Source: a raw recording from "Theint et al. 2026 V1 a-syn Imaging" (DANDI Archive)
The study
Lewy body dementias involve alpha-synuclein aggregates in cortical neurons and impaired visual perception. The authors injected primary visual cortex (V1) of Thy1-jRGECO1a mice with alpha-synuclein pre-formed fibrils, which seed aggregates, or a control solution, then imaged the awake mice through a cranial window over the following months.

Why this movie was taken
It is one of many recordings of spontaneous or visually evoked activity, not chosen for its content. Mouse 123, awake and head-fixed, 8 months after injection (fibrils or control not stated), V1, 42 µm deep. jRGECO1a brightens when neurons and their processes fire; it does not report aggregates. Left: fluorescence, fixed contrast. Right: dF/F of the same field against each pixel's 30th percentile, black 0% to white +60%, smoothed, dim pixels damped; faint flickering grain is photon noise. By protocol, gratings in one of 8 directions were shown to the opposite eye for 1 s, with 3 s of gray between; onsets and directions are not in the file. Excerpt of 59.6 s, 150 frames, 0.4 s apart, each averaging 4 raw frames (10 Hz). Pixels 1.1 µm. Frames were rigidly aligned; motion in depth remains, bleaching uncorrected. The view may be rotated or mirrored.

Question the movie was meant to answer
Which neurons or processes in this plane change in fluorescence while gratings are shown, when, and how strongly?

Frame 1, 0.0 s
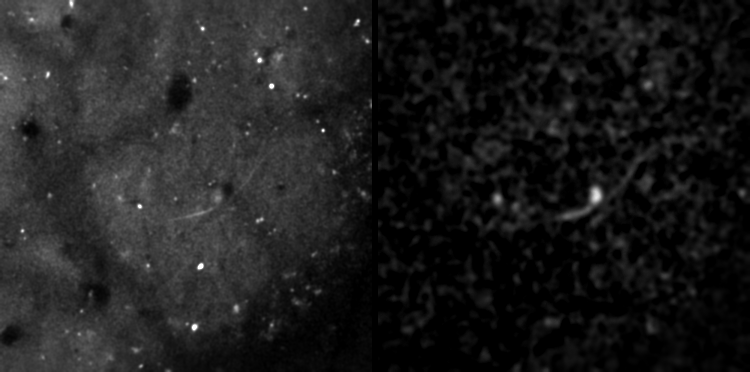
At 42 µm below the surface the plane lies in layer 1 of visual cortex, where there are few cell bodies. In Thy1 mice the indicator is mainly in pyramidal cells, so the diffuse glow is probably their apical tuft dendrites mixed with axons, too fine to resolve. The round dark gaps are probably blood vessels or unlabelled cells, and the larger dim regions may be shadows of surface vessels. When a neuron fires or a dendrite generates a local spike, calcium enters through voltage-gated channels, binds jRGECO1a and brightens it; the signal outlasts the spikes by hundreds of milliseconds. Gratings should drive direction-preferring cells, while running and arousal also change activity in layer 1.

The tissue is mostly quiet now, with one sparse exception. A curved process and the compact body at its end, beside a dark gap, stand above their own baseline, and a fainter process runs on beyond them. They may belong to one neuron, perhaps a dendrite with a branch point or a part turning out of plane, but continuity is unproven. A small separate spot is also raised. Most of the brightest puncta show little dF/F, so they are probably boutons at rest or autofluorescent deposits. One frame cannot tell a calcium rise from a shift in depth, nor whether a grating is on.

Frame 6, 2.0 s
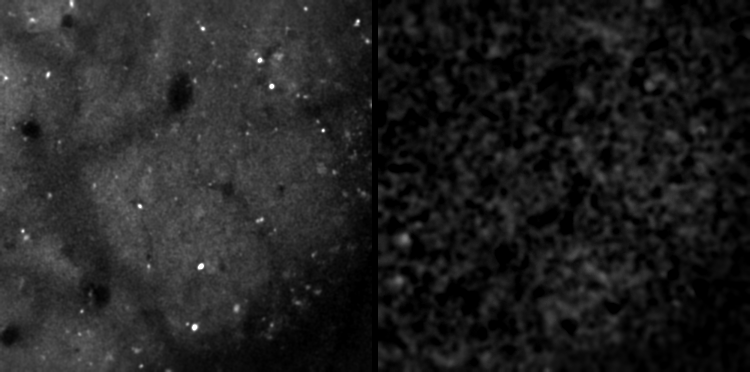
Neurites across the plane undergo a shared calcium rise, replacing the sparse activity at the start. The diffuse neuropil lifts by 0.4 s, is strongest around 0.8 to 1.2 s at very roughly 15 to 20%, and is nearly back to baseline by 2.0 s. Many tuft dendrites and axons probably fired within a few hundred milliseconds, their unresolved signals summing into a haze; the gradual fall over about a second probably reflects firing tapering off, since in V1 somata of anaesthetised Thy1-jRGECO1a mice the signal halves in only 0.11 to 0.18 s (PMC6181368). Several bright puncta do not rise with the haze, which argues against a change in illumination and makes non-responding fluorescence likelier for them. The vessel-like gaps are weaker evidence, because dim regions are damped in the dF/F view. A grating or a burst of arousal could drive this; recurrence every 4 s would favour the grating.

The curved process fades first, and its compact body stays bright at 0.4 s but is gone by 1.2 s, as expected for a decaying transient, though a depth shift could contribute. A separate small spot near the field's edge peaks around 1.2 s and outlasts the haze, suggesting its own activity.

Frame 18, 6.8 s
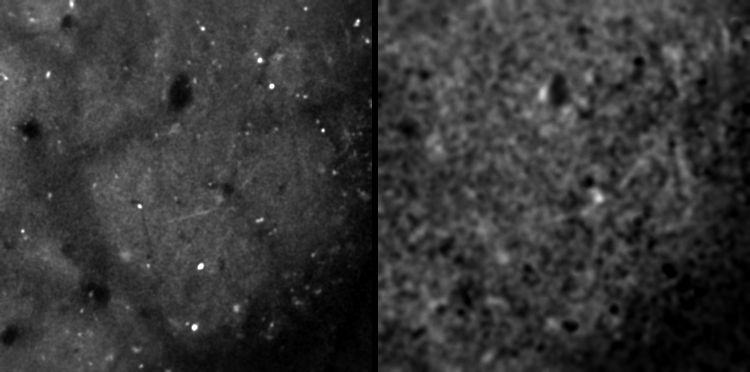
The neuropil goes through two further shared rises separated by a mostly quiet period. A moderate one peaks near 2.4 s, is still present at 2.8 s and is gone by 3.6 s; a weak lift passes at 5.6 s; and a stronger, field-wide rise at 6.8 s reaches very roughly 15 to 20%, up from near baseline at 6.0 s. Such speed fits many tuft dendrites and axons firing together, with calcium then cleared within a second. A body about 9 µm across, beside the fibre-rich margin, brightens by roughly 40% at 2.8 s and is still raised at 3.2 s, when the haze has nearly gone, so it was probably active itself. The two stronger rises lie a little over 4 s apart, close to the grating cycle, but the first event near 1 s does not fit that rhythm, so some of this may be spontaneous or arousal-driven.

At 6.8 s the tissue has probably also moved. A bright rim lies along only one side of the large vessel-like gap, and a thin straight neurite near the central gap, barely visible at 6.0 s, is now clear, while a punctum elsewhere has faded. Movement often accompanies running, which itself activates cortex. The rim, the neurite and the bright body beside the central gap therefore cannot be read simply as firing, and a depth shift becomes likelier for the curved process in the opening note too.

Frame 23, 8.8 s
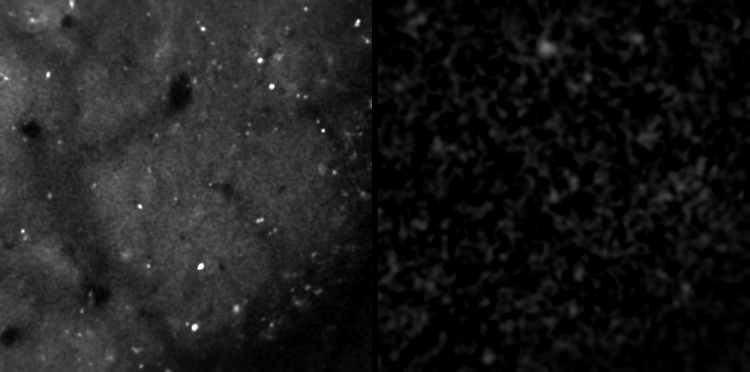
The neuropil falls back to near baseline by 7.6 s, then goes through another shared rise, partial at 8.0 s, about 15% across the field at 8.4 s and almost gone at 8.8 s. Synchronous tuft and axon activity remains plausible, but the 1.6 s between these peaks does not fit a grating every 4 s, so arousal, running or spontaneous activity probably contributes. The last fall, most of the signal within 0.4 s, is quick but possible for calcium alone: in V1 somata of anaesthetised Thy1-jRGECO1a mice the signal halves in roughly 0.11 to 0.18 s after a response (PMC6181368). Fine structure also changes during this fall, so tissue movement in depth may add to it.

The rim beside the large vessel-like gap and the body by the central gap outlast the haze at 7.2 s, then fade. The straight neurite fades over the same interval and is lost by 8.0 s, as if the plane had returned. A thin process beyond the vessel appears at 8.0 s, replaced at 8.4 s by a compact body that leaves a weak spot. This may be a decaying dendritic transient or a neurite crossing the plane.

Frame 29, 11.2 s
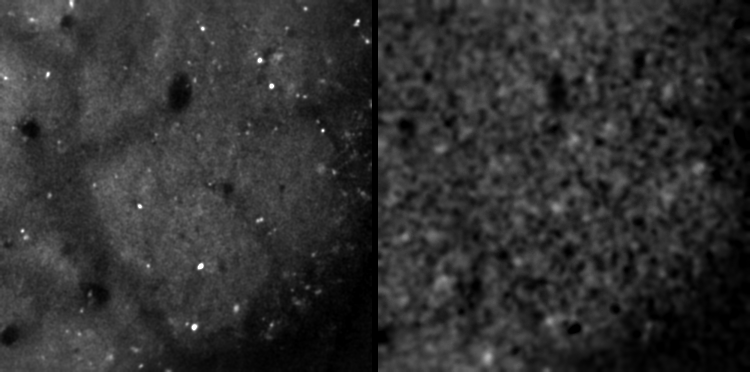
The neuropil first goes quiet, then enters a slower shared rise. At 9.2 to 9.6 s it sits at or below its own baseline almost everywhere. It begins to lift at 10.0 s, unevenly at first, and climbs to very roughly 10 to 15% across most of the field by 11.2 s, with no peak yet visible. This build-up, over more than a second, suggests firing that spreads or intensifies in many tuft dendrites and axons, unlike the abrupt swings before it. No straight neurite or one-sided rim appears, so movement looks less important here, though slow depth drift remains possible.

The timing falls loosely near the 4 s spacing of the 2.4 and 6.8 s events, but the early onset and gradual climb also suit arousal. The weak spot left beyond the large gap disappears by 9.2 s, while a small patch beside that gap glows then and fades by 10.0 s, possibly a process or a shift of the gap's edge.

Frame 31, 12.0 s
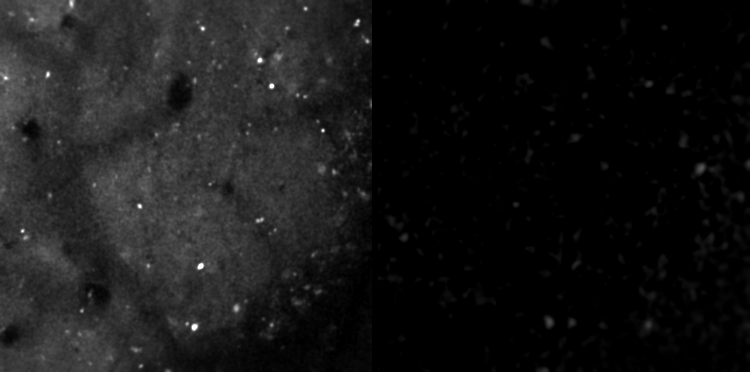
The shared neuropil rise ends abruptly. It has begun to ease by 11.6 s, unevenly: one side of the field dims while the middle and the opposite side stay raised. By 12.0 s it is at or below baseline almost everywhere. The slow climb still suits firing building up in many tufts and axons. Losing most of the signal within 0.4 s suits that firing stopping almost together, because calcium signals reported by this indicator in Thy1 mice can halve in under 0.2 s (PMC6181368). A small shift of the tissue may contribute: at 12.0 s the fibre-rich margin, weakly raised at 11.2 s, keeps more signal than the centre, and the brightest punctum near the lower margin goes from a dark spot to a bright fleck beside it.

A compact body near that margin is the best candidate for local activity. It brightens to roughly 40%, well above the haze, at 11.6 s and remains weakly raised at 12.0 s, like a decaying transient. At about 9 µm across it is too wide for a single bouton, so a thick dendrite or small soma is likelier; a depth shift could still mimic part of the change.

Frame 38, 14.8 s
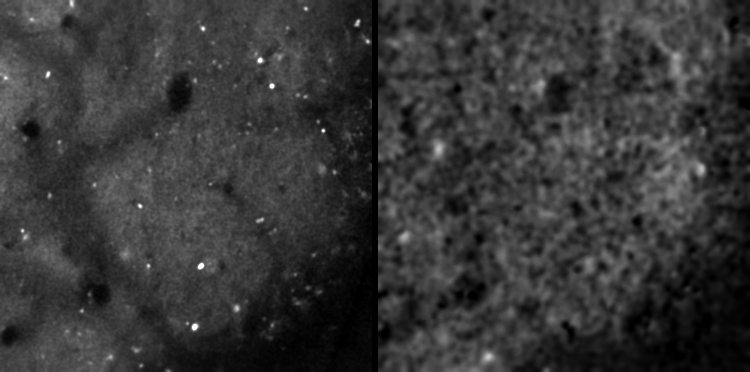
The neuropil stays quiet, then goes through another abrupt shared rise. From 12.0 to 12.4 s it sits at or below baseline. A weak lift at 12.8 s, stronger on one side, leaves a low, patchy signal through 14.4 s. At 14.8 s most of the field reaches very roughly 15 to 20%, strongest toward the fibre-rich margin. Many tuft dendrites and axons probably fired together. This peak comes 8 s after the one at 6.8 s, and the slower rise peaked near 11 s, so earlier notes may have underrated a grating rhythm on top of other events.

Two compact bodies look more local: one beside that margin, raised at 12.0 s, and one on the opposite side, both bright from 14.0 s before the shared rise. At roughly 7 to 9 µm across they are too wide for single boutons and are more likely thick dendrites or small somata. A thin branched process and a bright patch on one side of the large gap appear only at 14.8 s, so a depth shift may contribute.

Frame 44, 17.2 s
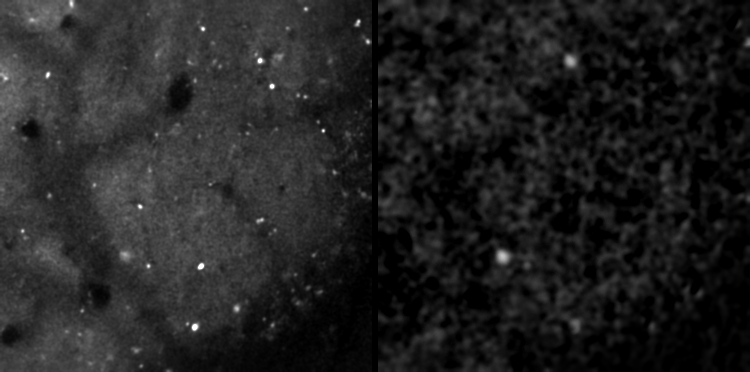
The neuropil goes through another brief shared rise, and several compact bodies stay active around it. The 14.8 s event fades by about half by 15.6 s, then most of the field jumps at 16.0 s to very roughly 20%, strongest away from the fibre-rich margin. About half is lost by 16.4 s, and a residue of about 5% remains at 16.8 and 17.2 s. Synchronous tuft and axon activity explains this well, because such a decline is no faster than this indicator allows. A peak 1.2 s after the last weakens the case for a grating rhythm alone.

A body beside the large vessel-like gap, absent at 15.6 s, is bright from 16.0 to 16.8 s and dimmer at 17.2 s. A second, nearer the lower gap, emerges at 15.6 s, peaks near 16.0 to 16.4 s and persists. Both are about 10 µm across. Their fast onset and slower decay fit calcium transients in thick dendrites or small somata, which are also too large to be altered much by a few micrometres of depth. Another body, opposite the margin, dims at 15.2 s without being lost and stays raised through 16.8 s, a sustained signal rather than one switching with movement.

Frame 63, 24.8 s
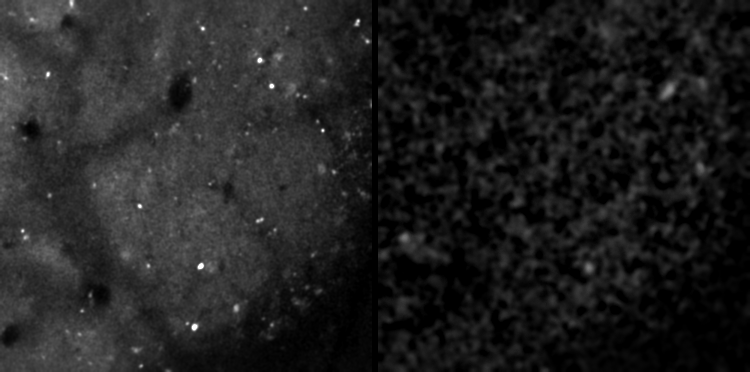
One compact body fires strongly during a mostly calm stretch of layer 1. Near the central gap, a body about 10 µm across rises from baseline at 20.8 s to nearly double its resting level at 21.6 s, is still about 70% above it at 22.0 s when the neuropil has fallen silent, and decays through 22.4 to 23.6 s. A burst of spikes in a thick dendrite or small soma is likely; a body this wide changes little with small depth shifts, and no arms accompany it.

The neuropil itself is raised by very roughly 10% at 18.0 to 18.4 s, at or below baseline from 19.6 to 20.4 s, and shows only modest lifts at 21.2 s, one-sided, and 22.8 s. The latter two are about 5 to 8%, and the second falls near the expected 4 s cycle.

The body near the lower gap dims steadily from 17.2 to 19.6 s and is lost by 20.0 s. Because it outlasts the haze, repeated spiking is likely. The body beside the large gap brightens again at 18.0 s and is gone by 19.6 s. A patch on that gap's other side glows at 19.6 and 23.6 s, when the haze is low, and probably enters the plane as the tissue shifts. At 24.8 s several scattered compact bodies are weakly raised, perhaps sparse local firing.

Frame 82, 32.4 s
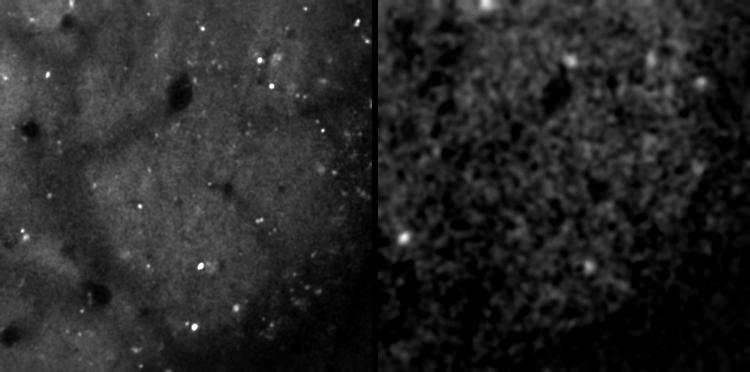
The neuropil leaves its calm stretch through a moderate shared rise from 25.6 to 27.2 s, drops below baseline at 27.6 to 28.4 s, rises by about 10% near 29.6 s, and climbs again to very roughly 10 to 15% from 31.2 to 32.0 s, strongest away from the fibre-rich margin and easing by 32.4 s. Synchronous tuft and axon firing remains plausible; the rises near 26.8 and 31 s are close to 4 s apart, the one between is not.

A body at one end of the large vessel-like gap is bright at 26.0 s and from 31.2 to 32.4 s, well above both rises, so it may be a thick dendrite or small soma recruited with the population.

The compact body near the central gap that fired at 21.6 s brightens again at 26.0 s, by about 50%, and fades over the next 0.8 s. By 27.2 s a thin straight neurite lies there instead, probably a different process. A spot among the puncta at the opposite edge from the margin rises from 25.2 s to about 50% at 26.8 s and fades over about a second; it then rises near 29.6 to 30.0 s and again toward 32.4 s. It roughly follows the haze but decays more slowly, so repeated local activity is likelier than movement through the plane.

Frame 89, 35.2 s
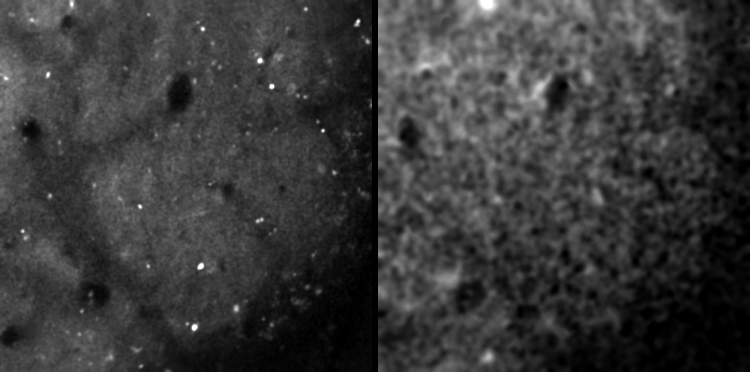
The neuropil falls quiet, then enters another shared rise, this time with clear signs of movement. The haze holds until 32.0 s and fades stepwise to its low at 33.6 s; this indicator can follow faster falls, so firing probably tapered off. It is back by 34.4 s and reaches very roughly 15 to 20% at 35.2 s, more on the side away from the fibre-rich margin.

As it rises, a one-sided rim grows beside the large vessel-like gap. The body beside the central gap and the straight neurite leading from it rise together, the body by about 45% at 34.8 s, and fade while the haze still climbs. The neurite may be crossing the plane, but body and process brightening together also suits a calcium transient in one cell. The similar pairing at 6.8 s suggests that running or arousal moves the brain and activates tufts and axons together, though behaviour is not recorded.

The spot among the edge puncta dims gradually until 33.6 s, as a decaying local transient would. The body at the large gap's end is nearly gone by 32.8 s and stands only a little above this stronger rise, which weakens my recruitment reading.

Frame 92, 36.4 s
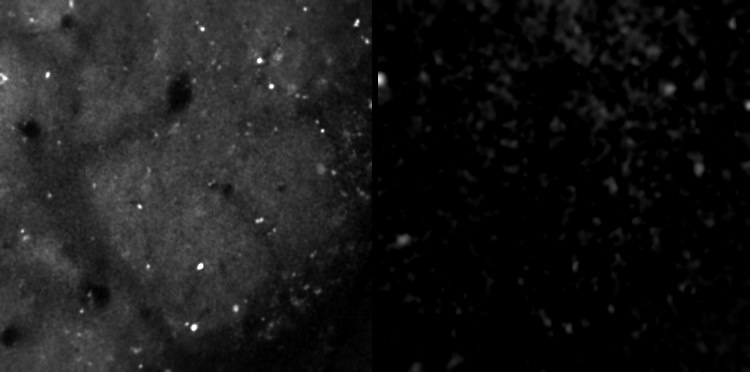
The neuropil holds its shared rise for about another second, then collapses. Tufts and axons stay raised by very roughly 15 to 20% through 36.0 s, easing slightly on the side away from the fibre-rich margin, and most of the field is at or below baseline at 36.4 s. A sustained plateau suits continued population firing, and the drop suits that firing stopping almost at once: calcium signals in Thy1-jRGECO1a neurons can halve in under 0.2 s (PMC6181368).

The tissue moves before this drop: the rim and straight neurite are gone by 35.6 s, and a dark gap among the edge puncta becomes partly filled by 36.0 s. The puncta then look much alike at 36.0 and 36.4 s and barely dim as the haze falls by nearly a fifth, which argues against both a large depth shift and a change in illumination or detection as the cause.

Compact bodies, one beside the margin and others among the puncta farther along the field's edges, stand out at 35.6 to 36.0 s at roughly 40 to 50% and remain weakly raised at 36.4 s. Outlasting the haze suggests decaying transients; at 7 to 10 µm across they are more likely thick dendrites or small somata than boutons, though their onset coincides with movement.

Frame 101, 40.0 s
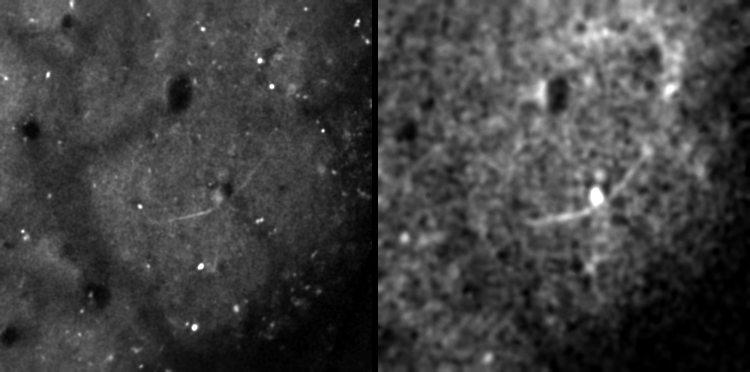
Layer 1 stays quiet, then one neurite brightens ahead of another population-wide rise. The neuropil remains near baseline through 38.8 s, with only weak diffuse lifts. At 38.8 s a compact body beside the central gap and arms on either side of it emerge together. By 39.2 s the body exceeds baseline by about 80% and a long curved process is clear, while the haze has only begun to lift. The arms dim at 39.6 s, and by 40.0 s, when most of the field is raised by very roughly 20%, weakest in the dim corner, the body has about doubled and its arms are clear again.

The arms meeting near the body make a single dendrite likelier than the opening note allowed, although the body, about 10 µm across, could also be a small soma. Its lead over the haze, by roughly 0.8 s, could be a dendritic calcium spike or a burst in that cell. The one-sided rim returns by 40.0 s and a ring-like structure at the opposite edge is lost, so the tissue has probably shifted in depth then, accompanying arousal perhaps, as at 6.8 and 35.2 s. Because the body was already strongly raised at 39.2 s, that shift cannot explain its first rise.

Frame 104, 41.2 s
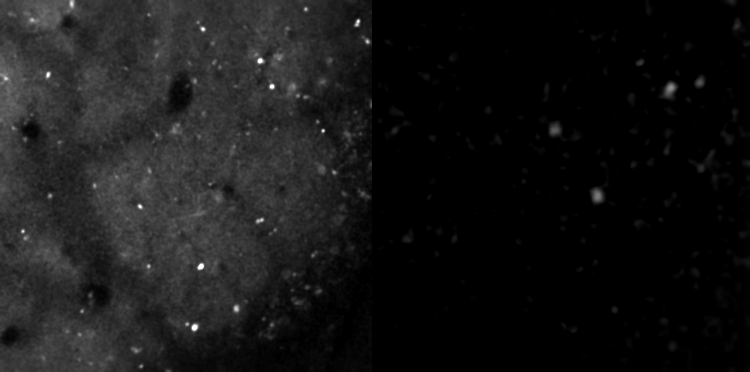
The population rise ends in steps, while a few compact structures outlast it. Haze from tufts and axons falls by about a third by 40.4 s, to under half by 40.8 s, and is at or below baseline almost everywhere at 41.2 s. The slow early decline implies that firing continued and tapered; the final drop is within what calcium clearance and this indicator's release of calcium allow, and needs no depth shift.

The presumed dendrite stays visible after the one-sided rim vanishes at 40.4 s, so the last note tied neurite and rim too closely, and a calcium transient gains support. Movement may still contribute: the body beside the central gap dims at 40.4 s and brightens again at 40.8 s, though renewed firing would do the same. One arm is nearly lost by then and the other by 41.2 s, leaving the body at very roughly 25 to 30%.

A body near the edge puncta is brightest at 40.4 to 40.8 s and also persists, probably a decaying local transient. Another, at one end of the large gap, appears only as the haze collapses, so it may have entered the plane.

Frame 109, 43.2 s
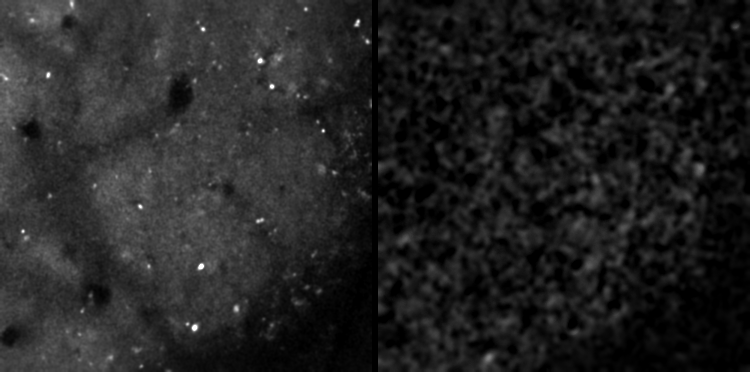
Layer 1 goes quiet, then goes through another shared rise that drains in steps. The neuropil is at or below baseline at 41.6 and 42.0 s, jumps to very roughly 20% by 42.4 s, and falls to about three quarters by 42.8 s and a low residue at 43.2 s. This graded decline, slower than the indicator's own decay in these mice, suggests tuft and axon firing that tapered rather than stopping at once. A bright patch on one side of the large vessel-like gap at 42.8 s suggests a slight shift.

The three compact bodies left at 41.2 s fade to under 10% together by 41.6 s, as expected of calcium transients that were already decaying. The ones beside the central gap and near the edge puncta return above the haze at 42.4 s, by roughly 50%, and were probably recruited again, though re-entry into the plane is possible. A body beside the fibre-rich margin and a spot by the lower edge are still faintly raised at 43.2 s.

This peak, and those near 31 and 35 s, fall close to a 4 s cycle extended from 6.8 s, so a grating rhythm deserves more weight, but rises are frequent enough for chance matches.

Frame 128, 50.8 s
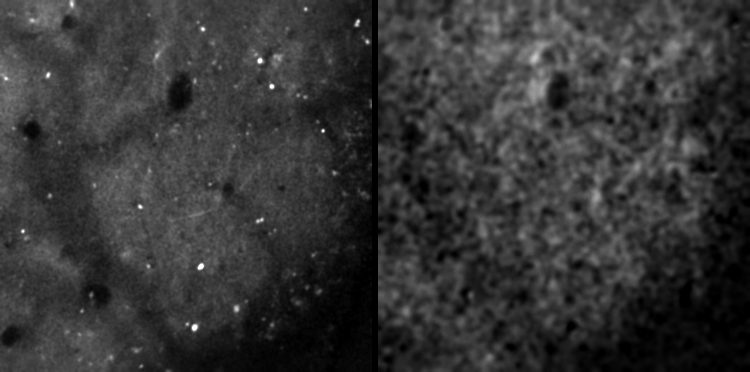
The presumed dendrite fires ahead of one population-wide rise, and layer 1 goes through a second after a quiet interval. The neuropil is at or below baseline at 45.6 s, raised by very roughly 10 to 15% at 47.2 s, near baseline by 48.4 s, nearly all below it at 49.6 s, and raised by very roughly 15 to 20% at 50.8 s, with only a weak lift near 49.2 s between. With the 42.4 s peak, the stronger rises fall close to a 4 s cycle, which strengthens the grating rhythm.

The body beside the central gap is already raised at 46.4 s and reaches about 65% with both arms at 46.8 s, while the haze is still near baseline; by 47.2 s it has nearly doubled. No one-sided rim appears then, so a dendritic calcium transient, or a burst in a small soma, is likelier than movement. Its fall to near nothing between 47.6 and 48.4 s is within this indicator's decay. At 50.8 s the rim returns and a curved process appears near the large gap, while the arm is visible with its body raised by about 40%, less than half the earlier peak. That combination probably includes a depth shift, perhaps accompanying arousal.

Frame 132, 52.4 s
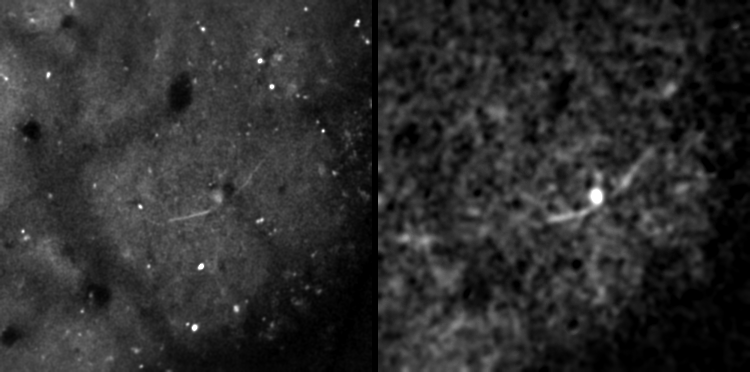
The presumed dendrite stays active while the surrounding population goes quiet, then strengthens. Haze from tufts and axons eases by about a quarter by 51.2 s and is near baseline at 51.6 s. The body beside the central gap, meanwhile, stands out at 51.2 s, holds at roughly 50 to 60% through 52.0 s and about doubles its resting level at 52.4 s, as the neuropil begins a more moderate, uneven rise. Two arms on either side of it brighten and lengthen together, and a short stub appears on the body. This fits one branching dendrite, perhaps an apical trunk splitting into its tuft, with calcium held up by repeated spikes; the body is about 10 µm across, so a small soma is also possible.

The one-sided rim has gone by 52.0 s, so the strongest signal comes without that sign of movement; slow drift in depth could still contribute. A rounded patch at 51.2 s vanishes within 0.4 s, which could be tissue crossing the plane or a brief local transient.

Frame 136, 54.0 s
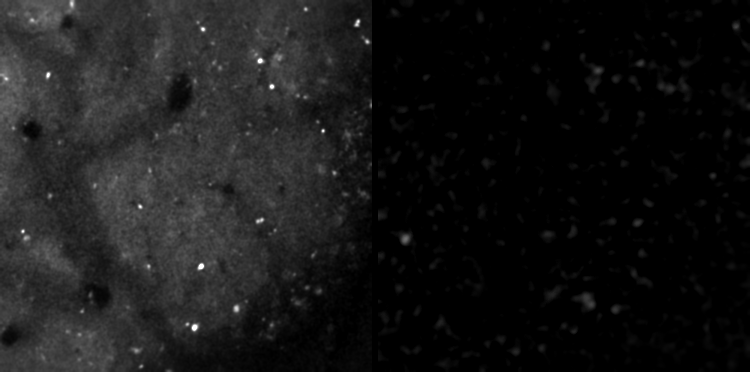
Layer 1 returns to quiet as the presumed dendrite's signal decays and the plane probably shifts. The body beside the central gap dims stepwise from about double its resting level to a weak remnant at 53.6 s and baseline at 54.0 s, slower than the indicator's own decay, so it probably kept firing at a falling rate. Its arms, however, are almost lost by 52.8 s. Thin dendrites can clear calcium faster than thick ones, but at the same moment a different long, curved neurite appears between the body and the fibre-rich margin, then fades by 53.6 s. One set of processes replacing another within 0.4 s is easier to explain by movement in depth, so at 52.4 s I relied too much on the missing rim. A brief calcium transient in the new neurite remains possible.

Haze from tufts and axons drains gradually, then falls below baseline at 54.0 s. This moderate rise lies between the expected 4 s peaks, so it was probably not grating-locked. A small spot far from the dendrite, among the edge puncta, stays at 30 to 40% from 52.4 to 53.6 s and outlasts the haze; it brightened in several earlier episodes too, so it is probably a repeatedly active process.

